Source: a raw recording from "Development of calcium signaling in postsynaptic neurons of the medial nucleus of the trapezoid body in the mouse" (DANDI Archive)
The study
The authors image calcium in neurons of the medial nucleus of the trapezoid body (MNTB), an auditory brainstem relay, in slices from mice aged one day to three weeks, spanning hearing onset at about day 12. Transmitter receptor agonists or trains of electrical stimuli are given, to ask how calcium signalling through these receptors changes with age.

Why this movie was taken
It is one of many recordings, here from a postnatal day 3 mouse (sex unknown) with GABA and glycine applied. Times, doses and whether they were given together or in turn are not stored. Widefield fluorescence of GCaMP, brighter when calcium rises. Left: fluorescence at fixed contrast, not corrected for bleaching. Right: change (dF/F) from each pixel's first 40 s, roughly bleaching-corrected; dark grey is none, black -2.4%, white +7.1%. Motion is not corrected: paired light and dark edges suggest tissue movement, slowly darkening cells may be bleaching, and bands or uniform shifts may be optical. 100 frames, about 6 s apart (every second raw frame), 0 to 594.9 s; pixels binned 4x4. No scale; orientation may be rotated or mirrored. The recording was not selected for its content.

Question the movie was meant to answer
Does calcium change in MNTB cells at this age when GABA and glycine are applied, and if so in which cells, when and in what direction?

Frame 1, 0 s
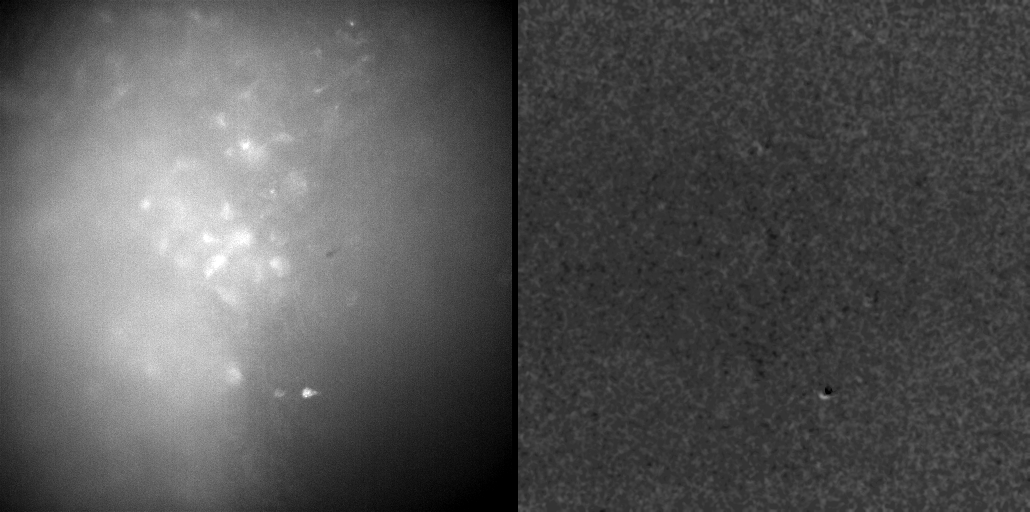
The MNTB relays sound timing: its principal neurons are driven by globular bushy cells of the cochlear nucleus, through the giant calyx of Held, and send glycinergic inhibition to other auditory nuclei. They also carry GABA-A and glycine receptors, both chloride channels. At postnatal day 3, more than a week before hearing onset, calyces are still forming and spontaneous cochlear activity is known to drive the pathway. In many neonatal neurons, NKCC1 loads chloride while KCC2 extrusion is weak, so opening these channels lets chloride out and depolarizes the cell. If that depolarization reaches the threshold of voltage-gated calcium channels, calcium should enter and GCaMP brighten. If chloride is already low, or the open channels simply shunt the membrane, little or no rise is expected. The drugs test which applies here.

For now the slice is at its reference state. A loose cluster of GCaMP-bright cell bodies, probably principal neurons, sits in hazy out-of-focus fluorescence, but their brightness reflects expression and depth as well as resting calcium. In the dF/F map, including the close-up, no cell stands out from noise, so no calcium response is detectable. The light-dark pair on the isolated bright cell below the cluster fits slight tissue movement.

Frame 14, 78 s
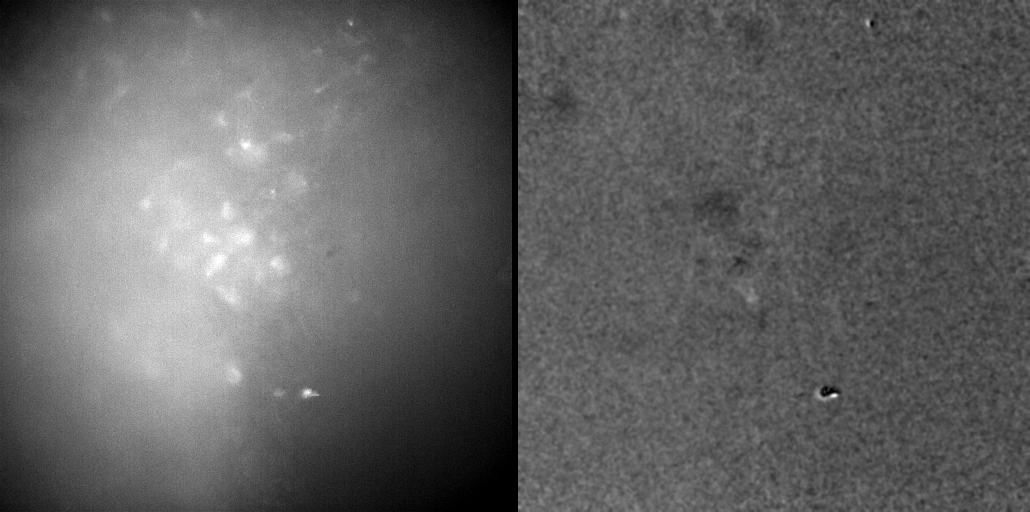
The MNTB neurons show no clear calcium rise so far, so nothing yet suggests that chloride channels are depolarizing them enough to open calcium channels. The bright cells of the cluster keep nearly the same GCaMP brightness. At 36 s many cells gain light and dark edges together, which fits a small shift of the slice. The dark bands at 24-36 s and the later uniform lift span cell-free areas too, so they are probably optical.

Two blurred, deeper sources do change. One at the upper side of the cluster dims by about 1% at 48 s, and a second, away from the in-focus cells, does the same at 54 s. Each falls within a single 6 s step and then stays low, with no light rim beside it. Bleaching would be gradual and displacement would pair loss with gain, so calcium probably fell in cells lying out of focus, for example when they stopped firing. The two fall separately and the in-focus neurons do not follow, so this is not yet evidence of GABA or glycine inhibition.

The neuron at the cluster's lower edge is very slightly brighter by 78 s, too little to call a response. Whether either drug has arrived is unknown.

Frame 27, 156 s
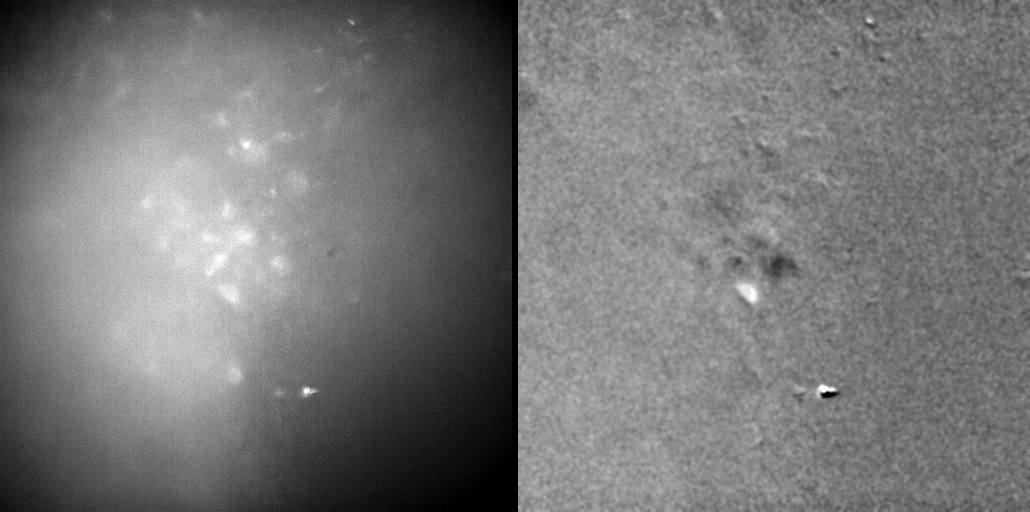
One neuron at the cluster's lower edge is probably accumulating calcium. Its GCaMP signal climbs steadily from about 78 s to near 3% above its surroundings by 150 s. The rise fills the cell body and its blurred surround, without the loss of halo that sharpening would give, and neighbouring somata keep their contrast, so drift into focus is a poor explanation. A depolarizing GABA or glycine response would probably begin faster and recruit several neighbours. The slow, solitary climb fits gradual calcium loading or the cell's own activity better.

Deeper sources switch abruptly between two levels. The outlying patch returns to its starting level at 102 s. A diffuse source near the upper margin brightens at 84-90 s and falls at 156 s. Beside the bright neuron, a soft-edged source wider than an in-focus soma drops by about 2% between 144 and 150 s. The in-focus cells around it neither move nor lose sharpness at that moment, so calcium probably fell in one deeper cell, perhaps as firing stopped or was inhibited.

Paired edges on many cells from 120 s show renewed tissue shift, and the field-wide lift is probably optical. The population still shows no shared calcium response.

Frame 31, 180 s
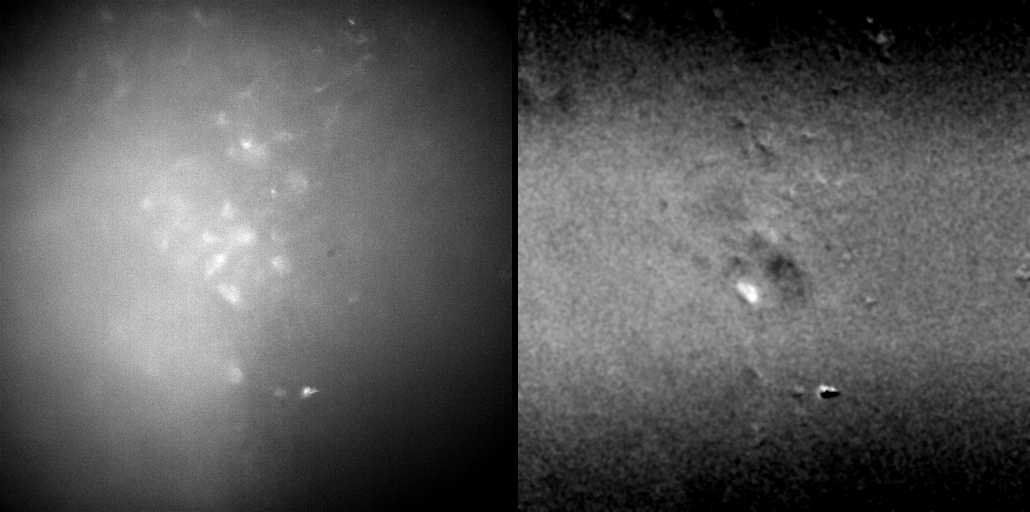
The neuron at the cluster's lower edge has probably stopped accumulating calcium and is holding it high: its GCaMP rise levels off without recovering or spreading to neighbours. Continued entry balanced by extrusion would give such a plateau.

The dimming at the cluster's side persists, and what looks like widening at 162 s is a second, separate deep source just below the first, dropping by about 1% in one step. It too has soft edges and no light rim. Two neighbouring out-of-focus cells have therefore probably lost calcium 12 s apart. The outlying patch falls again at 168 s. With the upper-margin source, four separate places have gone low between 150 and 168 s. A shared cause such as GABA or glycine silencing is possible, but they fall one at a time, and sources elsewhere had dropped earlier alone, so coincidence is possible too.

A tiny spot near the upper margin brightens at 174 s, as it did several times from 18 s on; it may be a small active process. The broad dark bands at 180 s cross cell-free tissue and are probably optical. There is still no coordinated calcium rise to suggest depolarizing GABA or glycine action.

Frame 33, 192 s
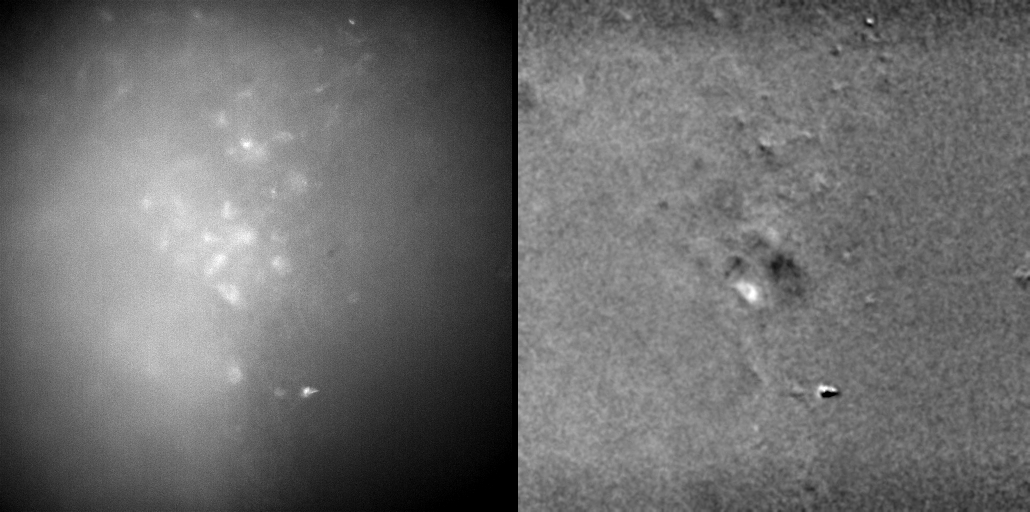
The neurons change little over these 12 s, and still no shared calcium rise points to depolarizing GABA or glycine action. The neuron at the cluster's lower edge keeps its raised GCaMP signal. Its brightest part looks slightly narrower than at 180 s, which is too small a change to call calcium recovery.

The two deep sources at the cluster's side both stay low, so whatever lowered their calcium is lasting tens of seconds. The outlying patch returns to its upper level by 186 s, so it does not share their timing. A smaller dim patch beside the bright neuron is now more distinct, but it belongs to an in-focus neighbour that fades gradually, as bleaching or slow drift would produce.

The broad dark bands largely clear by 192 s while these local differences remain, so the two have separate causes. Silent in-focus neurons could mean that chloride channels are shunting or only weakly depolarizing them, or simply that the drugs have not arrived.

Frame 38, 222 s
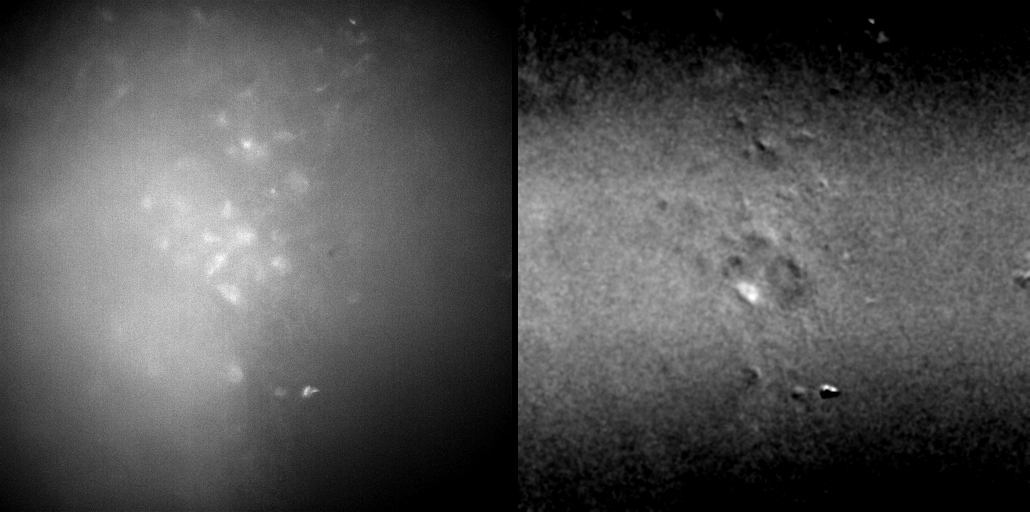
Several deep cells probably regain calcium together while the in-focus MNTB neurons stay unchanged. The upper-margin source brightens at 210 s, and at 216 s the upper of the two side sources and the upper-cluster source, low since 48 s, both return close to their starting level in one 6 s step. The lower side source stays low. What appears by 222 s as a grey centre with a darker rim is thus a recovered cell above one still low, beside an in-focus soma with a fading edge.

Resumed firing would restore calcium in this way. A soma moving into focus would also lose light from its halo, and no such loss accompanies these steps. The shared timing of distant sources could mean a common cause, including relief from GABA or glycine inhibition. However, the outlying patch falls again at 210 s, and drug times are unknown, so washout is not shown.

The neuron at the cluster's lower edge holds its raised GCaMP signal throughout, a stable state rather than a drug-like transient. No shared calcium rise appears in the cluster's in-focus cells. The broad dark bands return at 216 s and cross cell-free tissue, so they are probably optical, not inhibition of the population.

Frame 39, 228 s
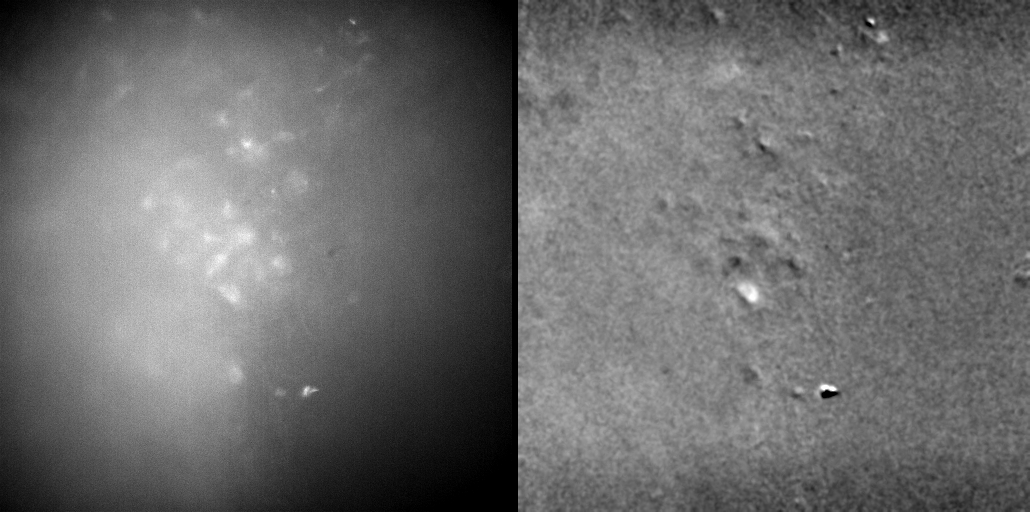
The lower of the two deep side sources regains its calcium signal in a single step at 228 s, 12 s after its upper neighbour. Each was therefore low for about 66 s. With the upper-cluster and upper-margin sources also recovered, four blurred sources have returned to their upper level within 18 s. Resumed firing in cells below the focal plane would explain this, and a shared influence on them is possible. The outlying patch is still low, however, so the recovery is not universal.

A return of the whole slice cannot explain it, because the neighbouring bright neuron keeps its raised GCaMP signal and the paired edges on the cell below the cluster remain. A small dark patch left on the upper side belongs to an in-focus soma's edge.

The broad lift across the field comes from the dark bands clearing, including over cell-free tissue, so it is not a population calcium rise. Depolarizing GABA or glycine action still has no support in the in-focus neurons.

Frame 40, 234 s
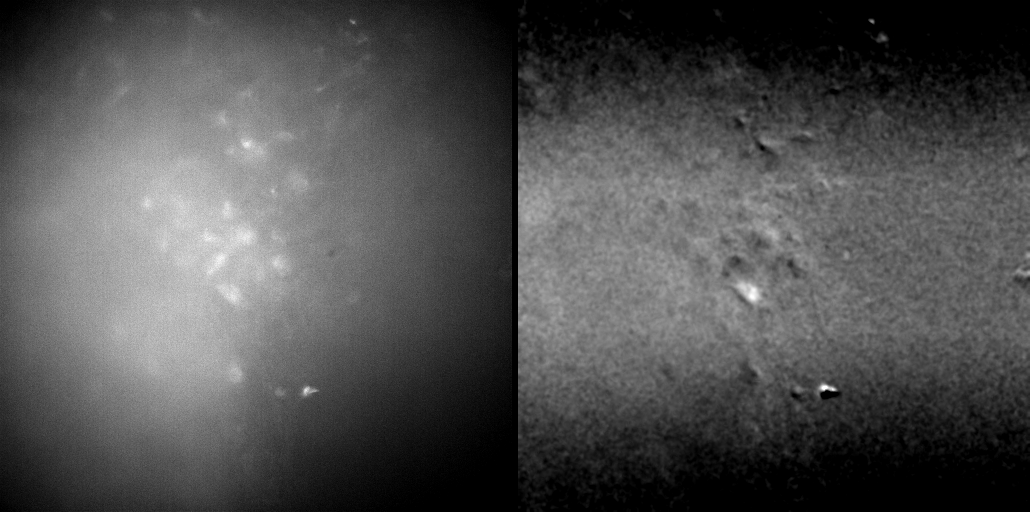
The MNTB neurons still show no shared calcium rise, so depolarizing GABA or glycine action remains unsupported. The neuron at the cluster's lower edge keeps its raised GCaMP signal but now has a thin dark margin along one side. Light-dark edges also mark a cell in the upper cluster, as expected from slice shift. That margin is probably displacement of the soma, not a local calcium fall.

The two deep side sources that recovered by 228 s hold their level, so their calcium has stayed up. The curved dark rim that remains there lies along the edge of an in-focus neighbour and fits displacement or slow fading.

The deep darkening at the upper and lower field margins is not a fall in neuronal calcium: it has straight fronts, ignores cell boundaries and covers cell-free tissue, so it is probably optical. Any small calcium change in cells there would be hidden.

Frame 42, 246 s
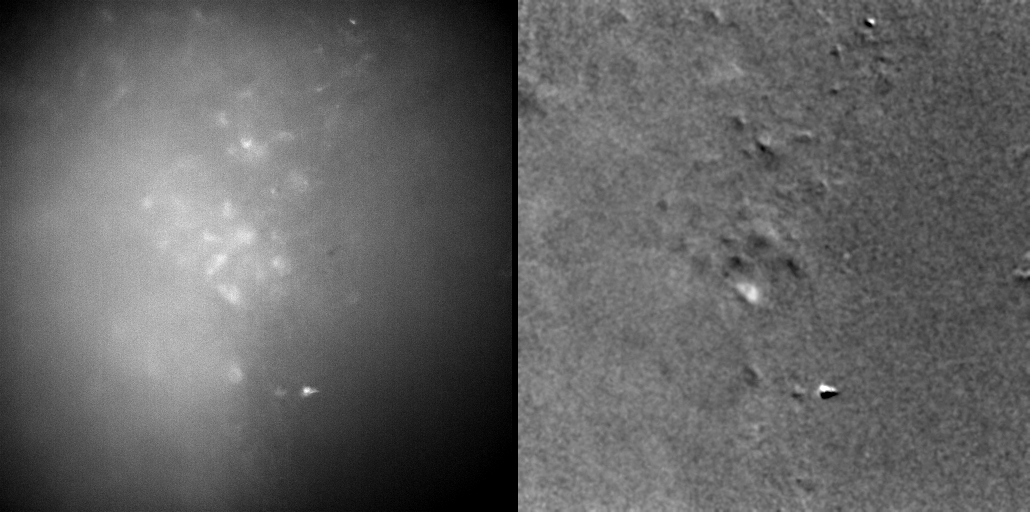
The MNTB neurons still show no shared calcium rise, and the test now reaches further. The dark bands, still present at 240 s, have cleared by 246 s, and the cells they covered near the field margins show mainly light-dark edges from movement. A sustained response there is therefore unlikely, though a brief one during the bands could have been missed.

The neuron at the cluster's lower edge keeps its raised GCaMP signal while its thin dark margin fades. A small sideways shift thus seems to explain the margin but not the whole plateau; lasting calcium elevation and a changed focal depth both remain possible.

Around it, small dim patches persist on or beside several GCaMP-bright somata. Those neurons may have slightly less resting calcium, perhaps because they fire less, but bleaching or focus drift would look similar. Without a clear common onset, the patches are weak evidence for GABA or glycine inhibition.

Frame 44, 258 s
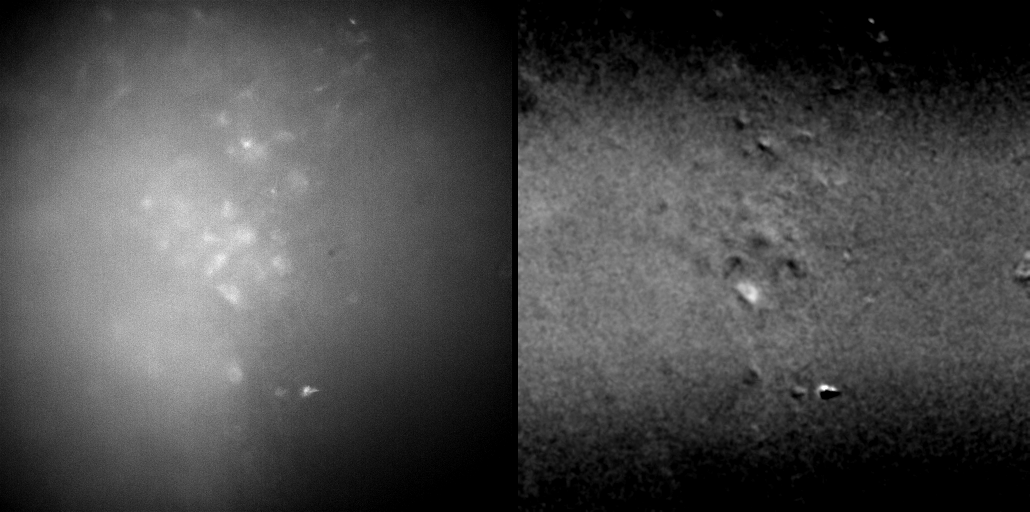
The MNTB neurons still give no shared calcium response, and those in the central cluster stay readable because the returning dark bands reach mainly the field margins. The bands cover cell-free tissue, so they are probably optical and not population inhibition, but they again hide small responses in marginal cells.

The neuron at the cluster's lower edge keeps its raised GCaMP signal, now for about 100 s. GCaMP usually decays within seconds of calcium clearance, so a real elevation this long would need continued entry or impaired extrusion, not one burst of firing. Its thin dark margin faintly returns at 258 s, as expected from small back-and-forth movement.

The deep sources beside it and in the upper cluster stay at their recovered level. The small dim patches on in-focus neighbours persist, and one forms an arc, more like the edge of a displaced soma than a calcium fall throughout a cell. These slow patches are therefore poor evidence for reduced firing or GABA or glycine inhibition.

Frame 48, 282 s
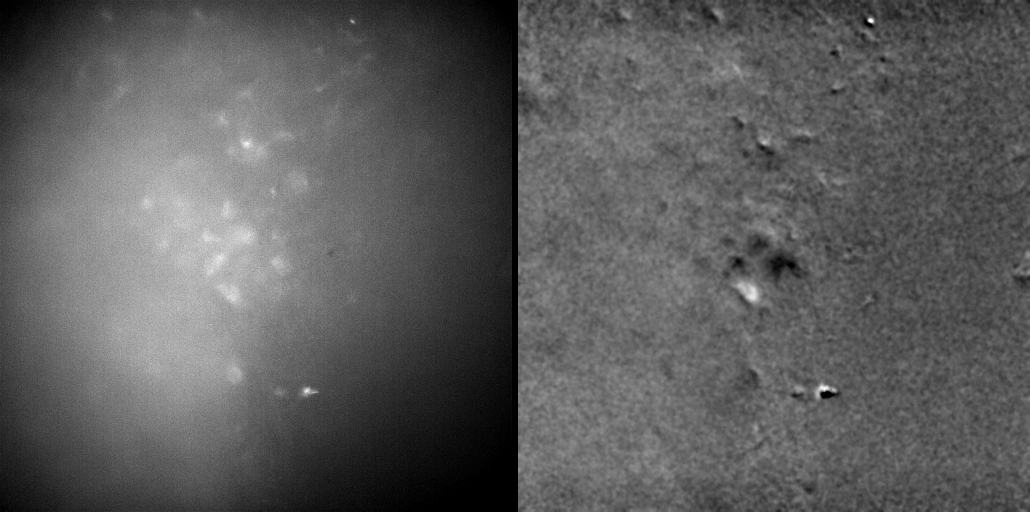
The upper of the two deep cells at the cluster's side has probably lost calcium again. Its GCaMP signal drops by about 1.4% between 270 and 276 s and stays low at 282 s. A fall this abrupt is not bleaching. The bright neuron and the lower side source keep their level, no light rim appears and the tissue hardly moves at this step, so displacement or refocusing is unlikely.

The same source dropped by a similar amount at 150 s and recovered at 216 s. Such switching between two levels would fit firing that stops and restarts, with calcium cleared once entry through voltage-gated channels ceases. Its blur leaves open whether it is a principal neuron or another cell type.

GABA or glycine could silence firing this way, but no other source falls with it and the in-focus neurons do not dim together, so a drug effect is unproven. With the optical bands cleared, marginal cells are readable again, and still no shared calcium rise supports depolarizing action.

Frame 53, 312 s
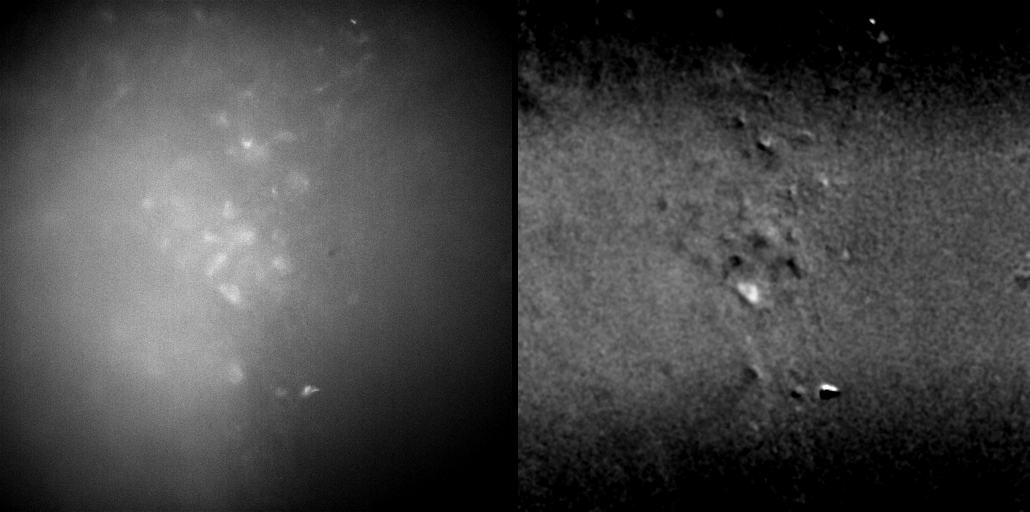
The upper deep cell at the cluster's side probably regains calcium at 294 s, in one 6 s step and to about its level before the 276 s fall. This low period lasted about 18 s, against 66 s for the first. Cells whose firing pauses and resumes could switch like this, whereas bath-applied GABA or glycine would usually act longer and on more cells, so drug inhibition looks less likely here. The source near the upper margin also falls at 288 s and returns by 300 s, close in time but not identical.

The slice does move slightly around 294 s, changing light-dark edges on other cells, but movement alone would not lighten a whole soft-edged source without darkening its border. The slanted rim left behind lies on an in-focus neighbour and may well be a displaced edge.

The neuron at the cluster's lower edge still holds its raised GCaMP signal. No shared calcium rise supports depolarizing chloride currents, although the probably optical bands at 312 s again hide marginal cells.

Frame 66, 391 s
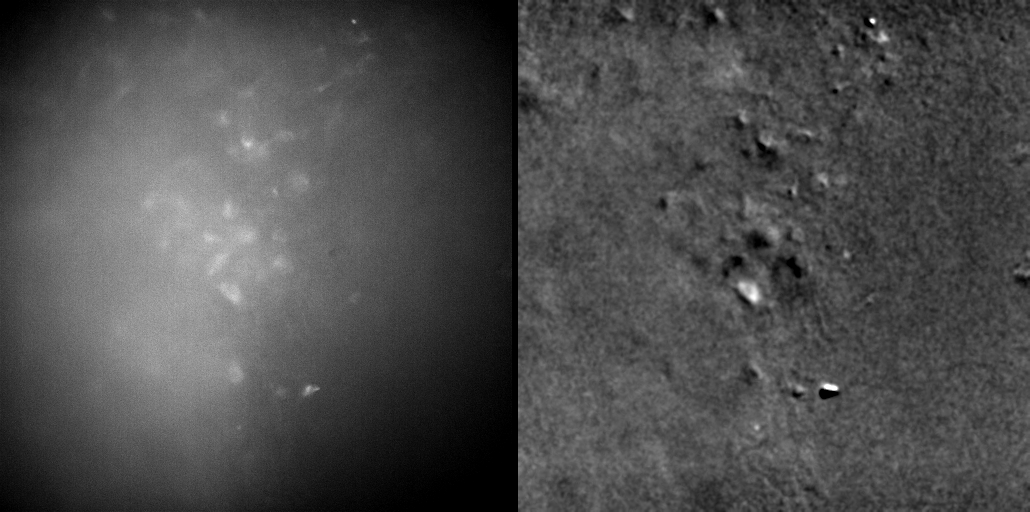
The lower of the two deep side cells has probably lost calcium for a second time. Its GCaMP signal falls by about 1% in one step at 349 s and stays low to 391 s, while the upper one keeps its recovered level. The low source beside the slowly fading edge of an in-focus neighbour is what gives the appearance of a ring around a greyer centre. The two cells therefore switch separately, which fits independent pauses in firing better than GABA or glycine reaching both. A halo lost by refocusing would not fall so suddenly or leave the adjacent cells unchanged.

The outlying patch is low again from 318 to 330 s, then recovers. A patch higher in the cluster deepens more gradually, consistent with bleaching, drift or slowly falling calcium.

The neuron at the lower edge still holds its raised signal. Marginal cells, readable between the recurring, probably optical bands, show no sustained shared rise. Depolarizing GABA or glycine action remains unsupported, and the local dimming is too restricted to demonstrate inhibition.

